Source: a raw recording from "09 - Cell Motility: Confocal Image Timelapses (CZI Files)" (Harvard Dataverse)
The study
The authors imaged live cells carrying a constitutive red reporter in hydrogels (3D culture inferred) to track cell motility. Species, cell type and gel composition are not stated. Conditions are Control, Stiff and CondMed (inferred: untreated, stiffened gel, conditioned medium), each with three gels and three fields per gel, in four sessions covering 2-12, 15-24, 37-45 and 65-74 h.

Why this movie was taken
It is one recording of this set, not chosen for what it shows: Control, gel 3, field 2, 15-24 h. Ten frames, 1 h apart, span 9 h; what hour 0 marks is unknown. Confocal, 10x/0.30. Both panels show the same 639 µm field (1.07 µm/pixel). Left, grey: red reporter, maximum projection of 27 planes (nominal step 5.67 µm), so depth is lost. Right: the same signal in red over brightfield, middle plane only, used by the authors to track gel drift. Fluorescence is smoothed, gamma 0.65, with the brightest parts saturated. Drift is uncorrected: motion shared by the whole field is gel or stage drift. Cells may brighten or fade by changing depth, and lack of red does not mean lack of reporter. Large round brightfield outlines are unidentified.

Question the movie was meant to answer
Do cells in this control gel change position or shape over these hours, beyond any shared drift, and if so how?

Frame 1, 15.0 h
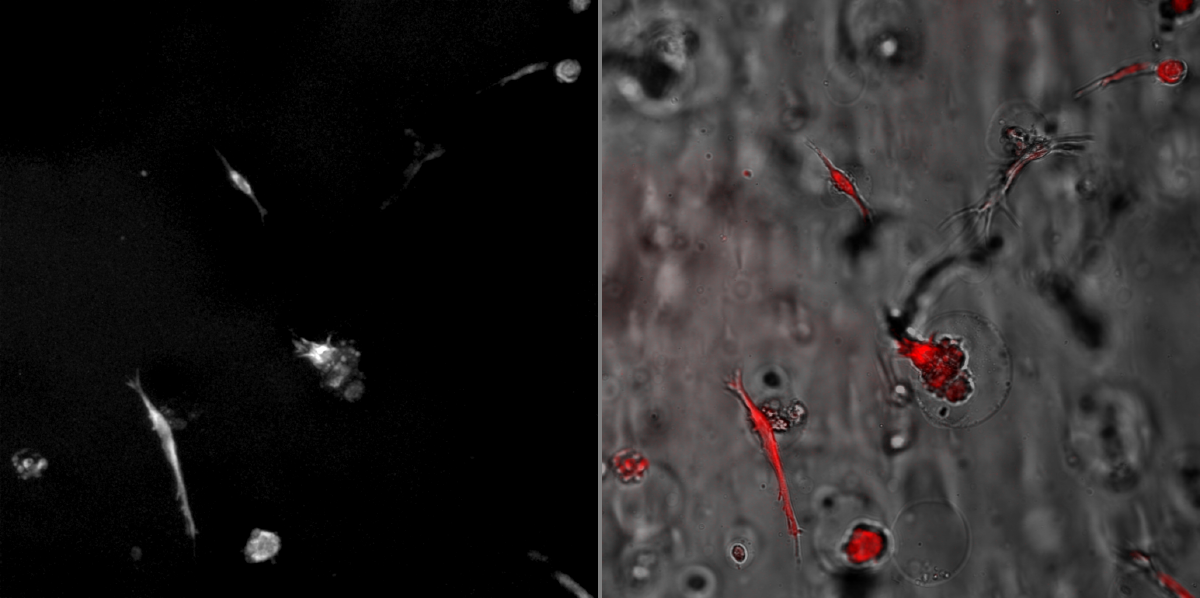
Reporter-expressing cells, apparently embedded in a 3D hydrogel, are caught in different degrees of spreading, from round to strongly elongated. In other 3D gels, a mesenchymal-type cell moves by pushing out actin-driven protrusions, gripping the matrix through integrins, and contracting to bring its body forward, often while cutting or squeezing through the mesh. The red reporter fills or marks the cells but does not report adhesion or force, so shape and position are the evidence here.

The longest cell is a spindle of roughly 190 µm, with a splayed, finger-like tip at one end and a slender process at the other, so it has already gained a long axis. Which end leads cannot be told from one frame. A shorter spindle lies farther up the field, and a dimmer cell has branched processes at both ends, best seen in brightfield. A central clump sits at the rim of a large round outline and sends bright spikes out from one side only; in projection they already reach about 14 µm past where the outline would close, perhaps the start of invasion into the gel. Other cells are still compact; one, at the left edge, is broken into bright lobes, which could mean blebbing or dying, or just vesicles. The coming hours will test whether these shapes extend, retract or travel relative to their neighbours.

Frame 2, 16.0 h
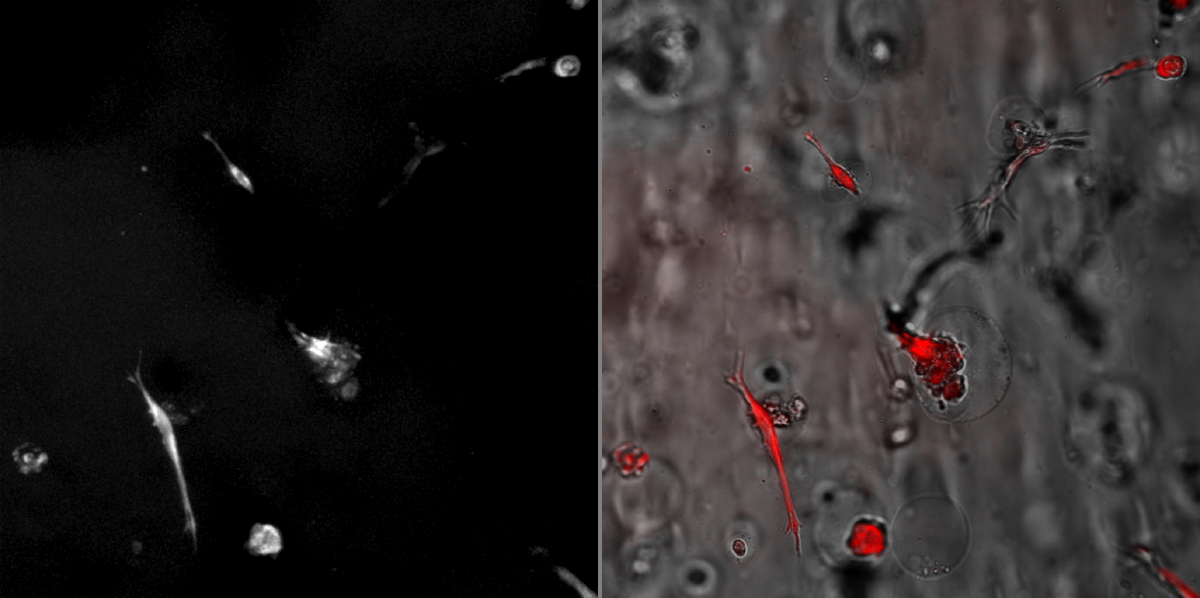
The gel cells are reshaping end by end, and none has clearly travelled. Most of the field, including the compact cells, shifts together by about 5 µm, so that motion is drift.

The shorter, upper spindle withdraws its lower tail by roughly 25 µm beyond drift, while its body stays nearly in place and its upper process fills with reporter. Brightfield shows a thin process there already, so it has probably thickened more than lengthened. In other matrices, a tail shortens when myosin contraction outpulls weakening adhesions. Here that would make the upper end the likely front, if the body follows.

The branched cell changes as much: in brightfield, the longest finger of its lower fan shortens by about 25 µm while the other fingers stay out, so single protrusions are withdrawn independently.

The long spindle pushes one fine filament of its splayed tip about 14 µm farther, while its opposite end and body hold, which fits probing of the gel by an actin-rich protrusion. The central clump draws its spikes into a longer taper, reaching about 10 µm farther on the same side, modest support for invasion. The lobed cell keeps its form, making vigorous blebbing less likely.

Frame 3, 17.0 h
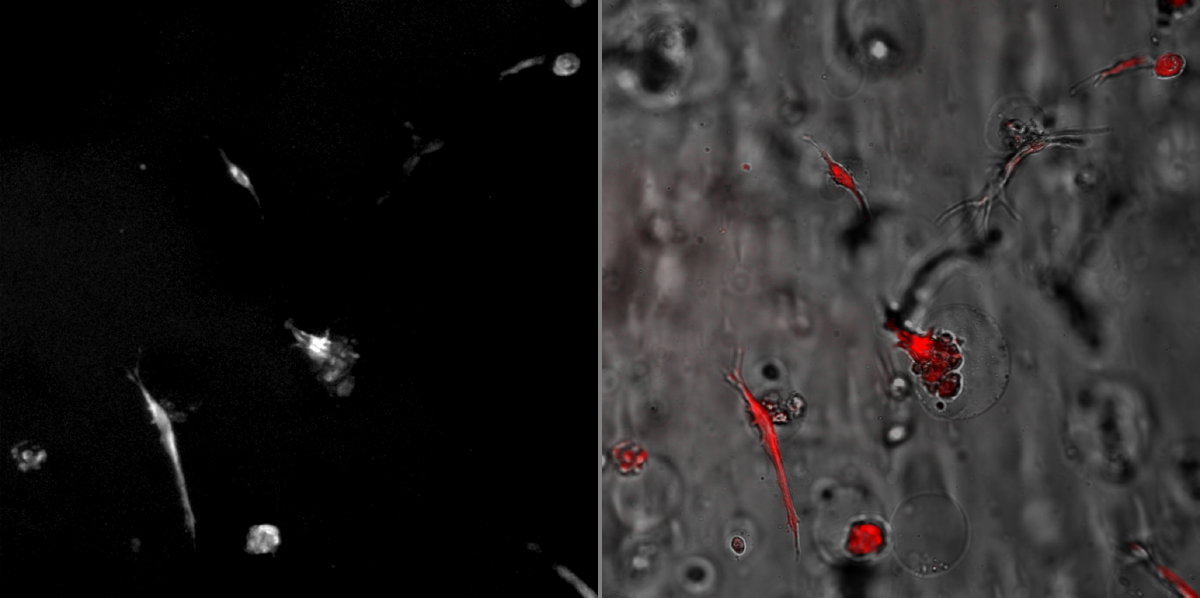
The gel cells keep probing from more than one end, and none has yet clearly carried its body forward. Shared drift is only about 2 µm.

The branched cell extends most, and at both ends. In brightfield, one process at its far end lengthens by about 22 µm, while the long finger it withdrew last hour is back at its earlier length, about 25 µm farther out. It is therefore spreading into the gel in two opposite directions, and the returning finger probably follows its old track.

The upper short spindle reverses its earlier change: it pushes its lower process back out by roughly 25 µm while its upper process fades in the reporter but persists as a thin strand in brightfield. Its body barely moves. This weakens my suggestion that the upper end was the front. The cell probably alternates protrusion and contraction between its ends, although a depth change could explain part of the fading.

The long spindle holds its body, main filament and opposite end, with little change in its side fingers, suggesting still-anchored ends. The central clump's taper gains a small knob at its tip without advancing, so invasion gets no further support.

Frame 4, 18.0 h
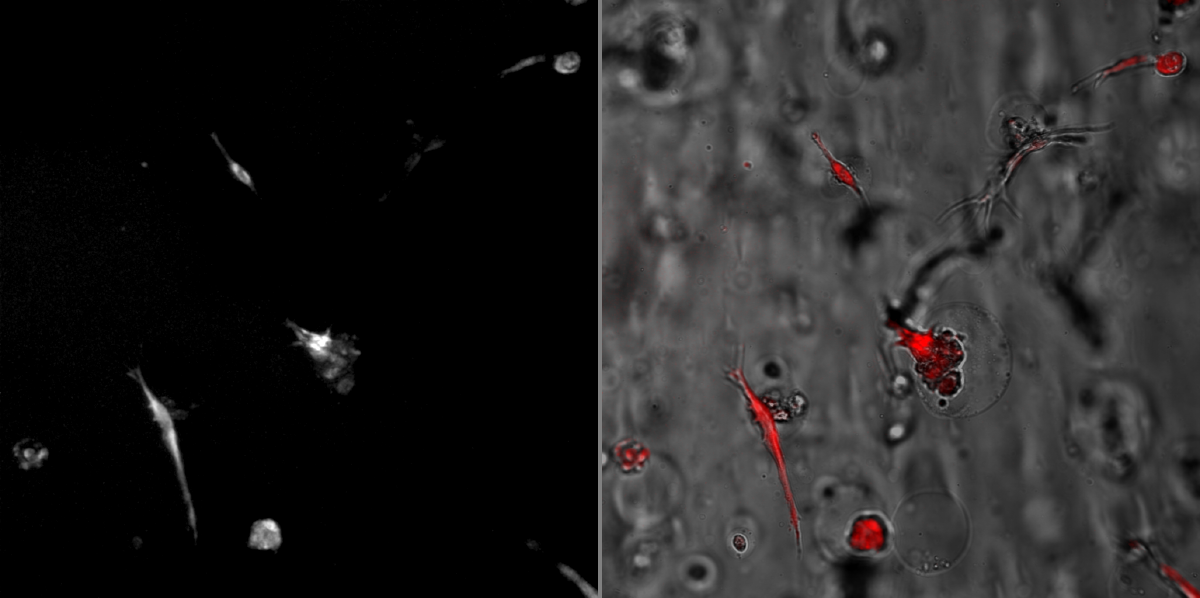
The upper short spindle flips polarity again. It pulls in its lower process by roughly 20 µm in the reporter and refills its upper one, which is now bright to a small knob at its tip, while its body stays within the field's shared drift of about 3 µm. This near-repeat of its 16 h shape supports alternating ends with no stable front. Brightfield still shows thin strands at both ends, so much of the change is probably cytoplasm moving between processes that persist; some tilt in depth cannot be excluded. In other work, many mesenchymal cells in 3D matrix cycle protrusion and retraction at both ends, and such competing protrusions make for slow translocation (PMC9395190).

The long spindle keeps both ends nearly fixed. The finest filament of its splayed tip fades in the reporter but still stands at full length in brightfield; reporter signal is lower across the field this hour, so the fade says little about the cell. The branched cell keeps both its fan and the process it lengthened last hour, so that extension is holding. The central clump's taper does not advance, and the compact cells only drift. Net travel remains negligible after three hours.

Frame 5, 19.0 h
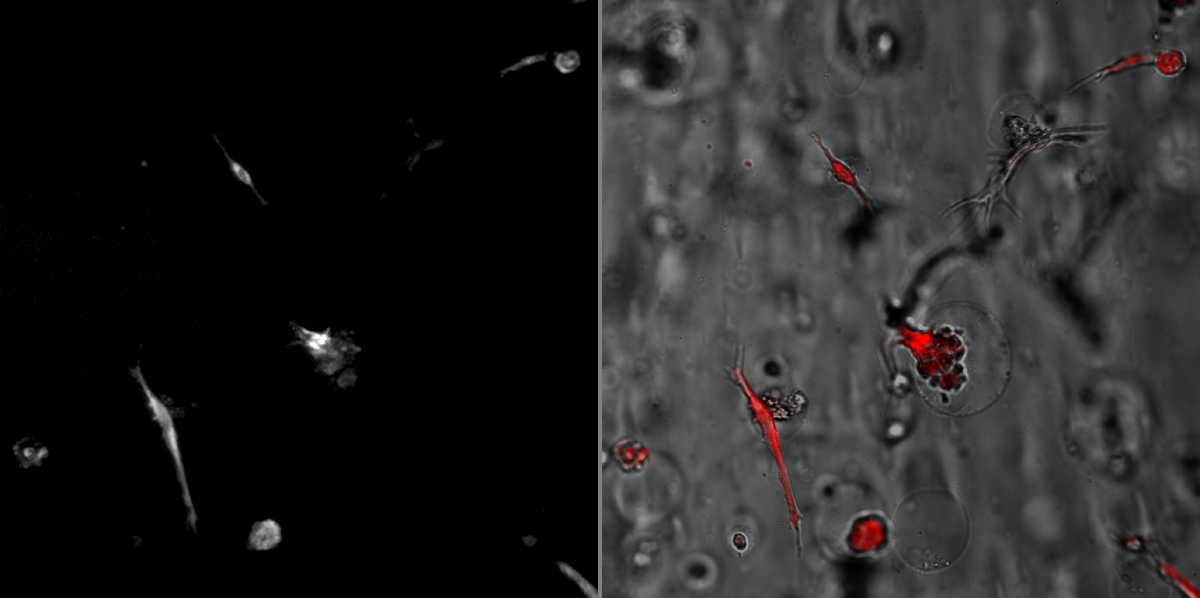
The upper short spindle flips once more: its lower process regrows by about 20 µm as its upper one dims and thins, again around a nearly stationary body. The repeat strengthens alternating ends over directed movement.

The long spindle stays anchored at both ends. Reporter at its lower end gathers into a blunt knob about 6 µm short of its earlier reach, but the thin strand beyond does not shorten in brightfield, and the whole field is dimmer in the reporter. A small retreat of cytoplasm is possible, but the end has not visibly lost its hold. At the splayed end, the fingers gather into a narrower tip without advancing, and the fine filament ahead keeps its length in brightfield. Neither end is a candidate front.

The central clump's taper draws back by about 5 µm, so its spikes can shorten as well as grow, which weakens the case for steady invasion. The branched cell shortens its longest finger by about 7 µm and holds its far process. Compact neighbours shift only about 1-2 µm.

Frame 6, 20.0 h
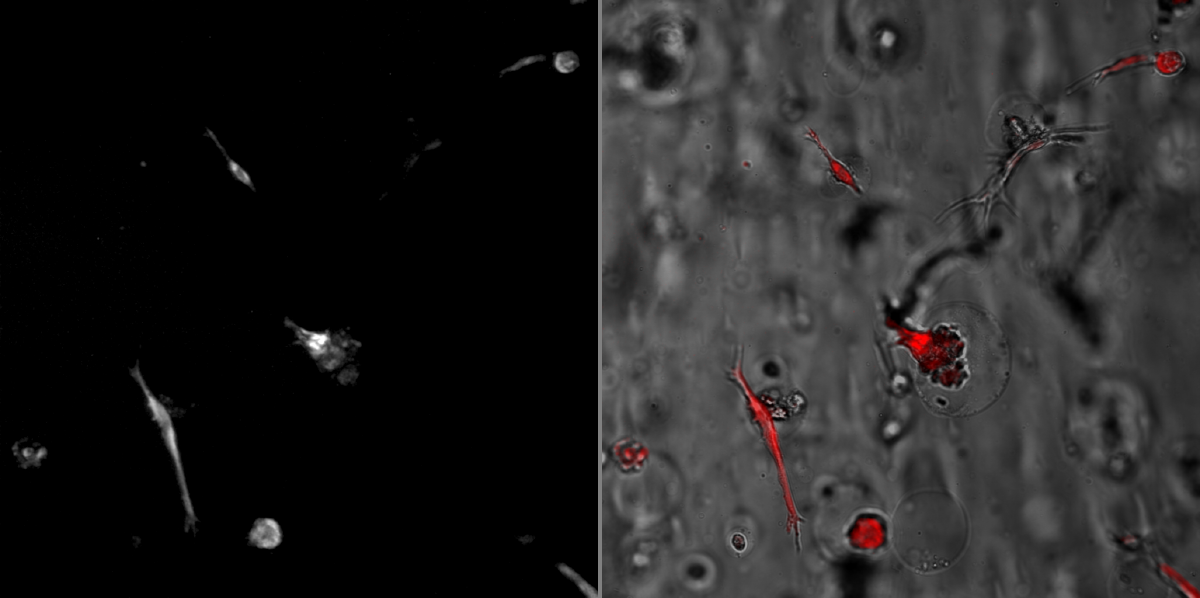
The cells keep testing the gel from both ends. The central clump regathers its spikes into one longer taper, reaching about 6-7 µm farther, beyond a shared drift of about 1 µm. This only restores the reach it had at 18 h, so it looks like a protrusion cycling over the same ground rather than new invasion. Its lower lobe pulls in slightly, reopening a gap to a small dark particle that already lay loose inside the round outline at 15 h. The particle changes orientation from hour to hour, so the space around the clump may be softer than the surrounding gel.

The long spindle's blunt lower end opens again into short fingers around the persisting strand, while its splayed tip scarcely changes. Both ends can therefore still protrude, with no stable front.

The upper short spindle flips again, withdrawing its lower process by roughly 20 µm and extending its upper one by about 10 µm around an almost stationary body. The branched cell regains the finger length it lost last hour.

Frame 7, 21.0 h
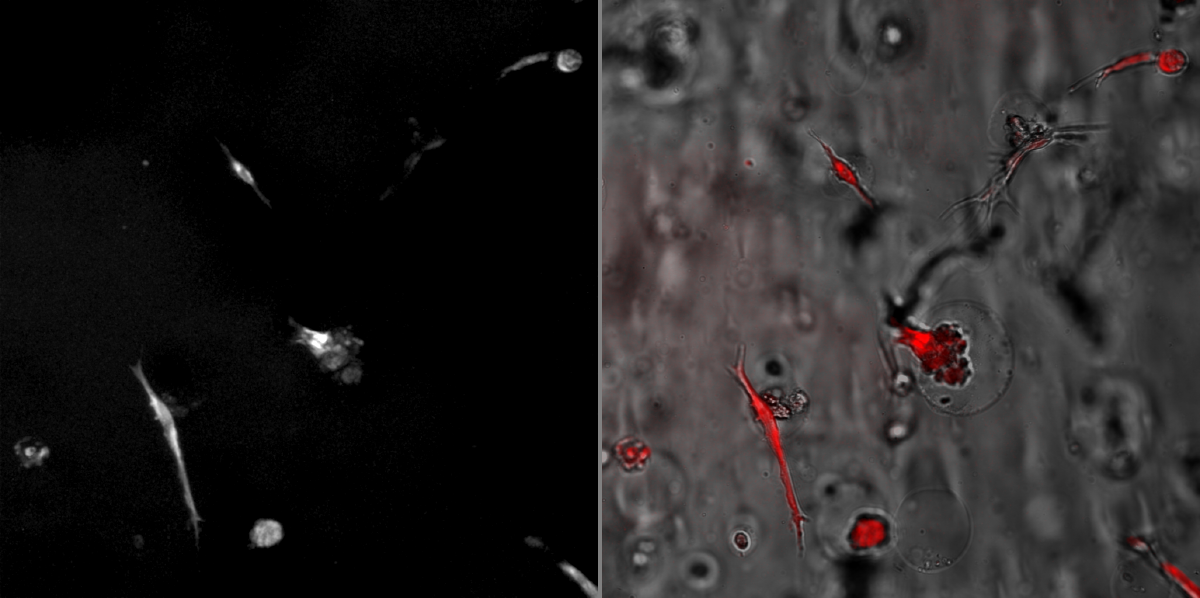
The upper short spindle flips once more, still without transporting its body. It refills or extends its lower process by roughly 25 µm while its upper process loses about 20 µm of visible reporter. Its body stays within about 2 µm of where a shared drift of 2-3 µm would put it, and brightfield still shows the upper strand. This again fits cytoplasm shifting between processes that remain attached.

The long spindle lengthens the thin strand at its lower end by about 6 µm in brightfield, and reporter now fills much of it, so this end is probably protruding. At the splayed end, reporter shows the fine filament again, but brightfield shows it never left; the reporter signal has risen across the field this hour, which makes faint tips easier to see.

The central clump does not sustain its reach. Its taper reopens into separate spikes, with the tip level or slightly withdrawn, so support for invasion weakens. The branched cell keeps its fan.

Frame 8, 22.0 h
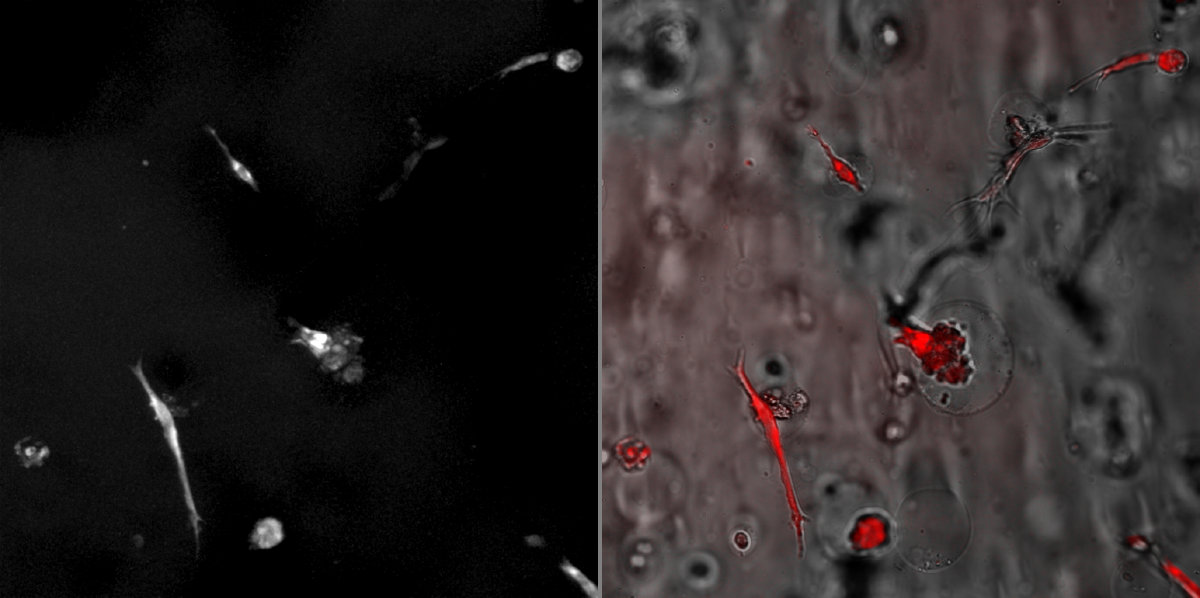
The upper short spindle reverses again, pulling in its lower process by about 20 µm while reporter refills its upper one about 18 µm farther, as far as the strand that brightfield already showed at 21 h. Its body and the compact neighbours stay within about 1-2 µm, so drift explains none of this. The opposed, nearly equal changes suggest contraction at one end pushes or frees cytoplasm into the other, along a track the cell already occupies. A tilt in depth remains possible. The reporter haze has spread, but haze would not make the lower process disappear.

The long spindle begins to withdraw the fine filament at its splayed end, which shortens by about 7 µm in brightfield after six hours extended. Its lower strand keeps the length it gained last hour, so the extra reporter there is probably brighter signal rather than growth.

The branched cell likewise shortens the longest finger of its fan, by about 10 µm, while its far process holds. The central clump keeps its separate spikes, with the uppermost dim and rounded at its tip, and gains no ground. These cells remodel their ends far more than they travel.

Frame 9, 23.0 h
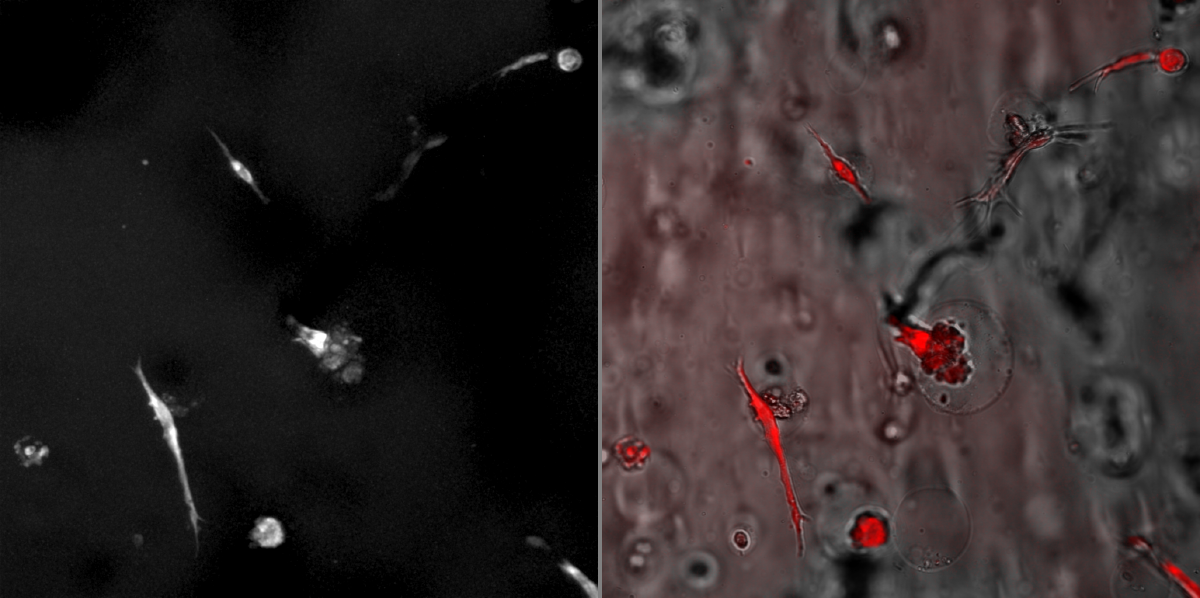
The upper short spindle returns reporter-filled cytoplasm to its lower process, which reaches about 15-18 µm farther around a nearly stationary body. Its upper process thins and loses its bright knob this time, but its tip barely retreats, and brightfield still shows the strand. The cell has therefore become longer rather than simply trading length between ends. The lower end has probably protruded, or refilled an existing strand, while the upper attachment held. This loosens the strict one-end-in, one-end-out pattern I described at 22 h, though neither end has become a lasting front.

The long spindle and the branched cell both go on retracting. The spindle's fine filament shortens by about another 8 µm, back to its 15 h length, while its lower end holds with a clearer side finger. The branched cell's longest finger loses about another 13 µm, but its other fingers and far process stay out, so protrusions are given up one at a time.

The central clump's uppermost spike fills more brightly toward its tip, and the spikes lie closer together. The rounded lobes stay put and the tip gains no more than a few micrometres, so this is redistribution or gathering, not convincing invasion. Compact neighbours hardly shift, so drift is negligible.

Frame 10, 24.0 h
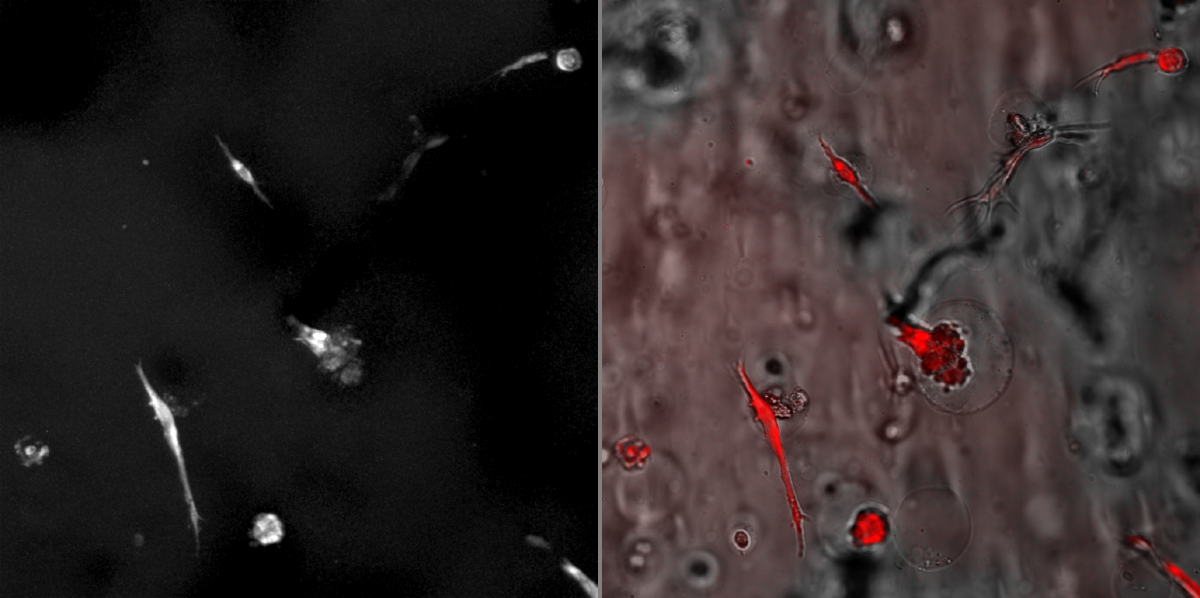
The upper short spindle shortens its upper end for real this time. The tip draws in by roughly 10 µm while the lower process reaches about 6-8 µm farther, yet the body does not measurably move with them. The upper strand also ends closer to the body in brightfield, so the cell has probably lost hold there rather than just emptied a process that stays attached. This suggests a lower-end bias, but one step after so many reversals is not a stable front.

Beside the round cell near the upper right, the tail's main strand draws back its tip by about 5 µm and loses the reporter bead there, while the rest of the strand carries more reporter. A side branch keeps growing; it has lengthened by roughly 20 µm since 15 h, mostly in the last three hours. A reporter gap between tail and round body leaves open whether they are one cell or two.

The branched cell extends its longest finger again, by about 15 µm, so last hour's loss was not final. The clump's brightest region splits and moves toward the spikes, but the tip gains no ground. The long spindle holds, and drift is about 1 µm. Over these nine hours, cells have reworked their ends without clear net travel.

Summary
The elongated cells probably hold the gel at several points while actin-driven protrusion and myosin-driven contraction reshape their ends. This mechanism is known from other 3D matrices; the reporter shows only shape and position.

From 16 to 23 h, the upper short spindle alternately withdrew and refilled its lower process by about 15-25 µm. Its upper process often changed in the opposite sense, and brightfield showed persisting upper strands. At 23 h the upper end held while the lower extended; at 24 h the upper end shortened. The body mostly followed the gel.

The branched cell was as active in brightfield. It withdrew one long finger by about 25 µm at 16 h, restored it at 17 h, lost most of it again by 23 h and partly regrew it at 24 h, while a process at its far end lengthened by about 22 µm at 17 h and stayed. The long spindle extended a fine filament by about 14 µm at 16 h, held it to 21 h and withdrew it by 23 h; its lower strand gained about 6 µm at 21 h. The clump's spikes reached farther at 16 h, drew back at 19 h and recovered at 20 h, passing roughly 14-25 µm beyond where the round outline would close, while its body stayed within it. The tail beside the upper right round cell grew a side branch by about 20 µm. The compact cells did not spread.

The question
Partly answered. Shape change beyond drift is clear: the upper short spindle's lower process is long at 17 h, short at 20 and 22 h, and longer again at 24 h, while compact neighbours keep their form. Net travel is not evident. Between 15 and 24 h the compact cells and the short spindle's body move roughly 12-18 µm in the same direction, mostly shared drift; the spindle's body stays within about 3 µm of the gel, too little to assign to migration. The clump's tip gains perhaps 10-14 µm, nearly all by 16 h. Reporter signal falls to 19-20 h and rises to 24 h here and in two other control fields, so fading or filling of faint processes counts only where brightfield agrees. Depth movement is lost in projection, only a few cells are visible, and nine hours may miss slow or intermittent migration. One control field gives no treatment effect.

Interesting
1. The short spindle reverses at nearly every frame. This could be competition between two anchored ends. I am confident of the shape change but not of its rhythm: fibroblasts in cell-derived matrix contract and relax at both ends every 6-8 minutes (PMC9395190), so hourly sampling could alias a faster cycle. Compact neighbours do not alternate, which argues against whole-field focus jumps. Image every 1-2 minutes in 3D with an actin reporter, then inhibit myosin.

2. The clump's spikes stay on one side, beside a dark curved structure in brightfield that leads toward the branched cell. The structure could guide protrusion, or the clump may simply grip the gel only there. Confidence is low; the structure is unidentified and out of focus. Image matrix and nuclei in 3D, and track beads for traction.

3. Compact cells, including the lobed one, keep their form for nine hours beside actively protruding cells. They may be poorly adherent, confined or dying. I am fairly sure of the contrast, not its cause. Test with viability and apoptosis dyes, adhesion markers and local stiffness mapping.

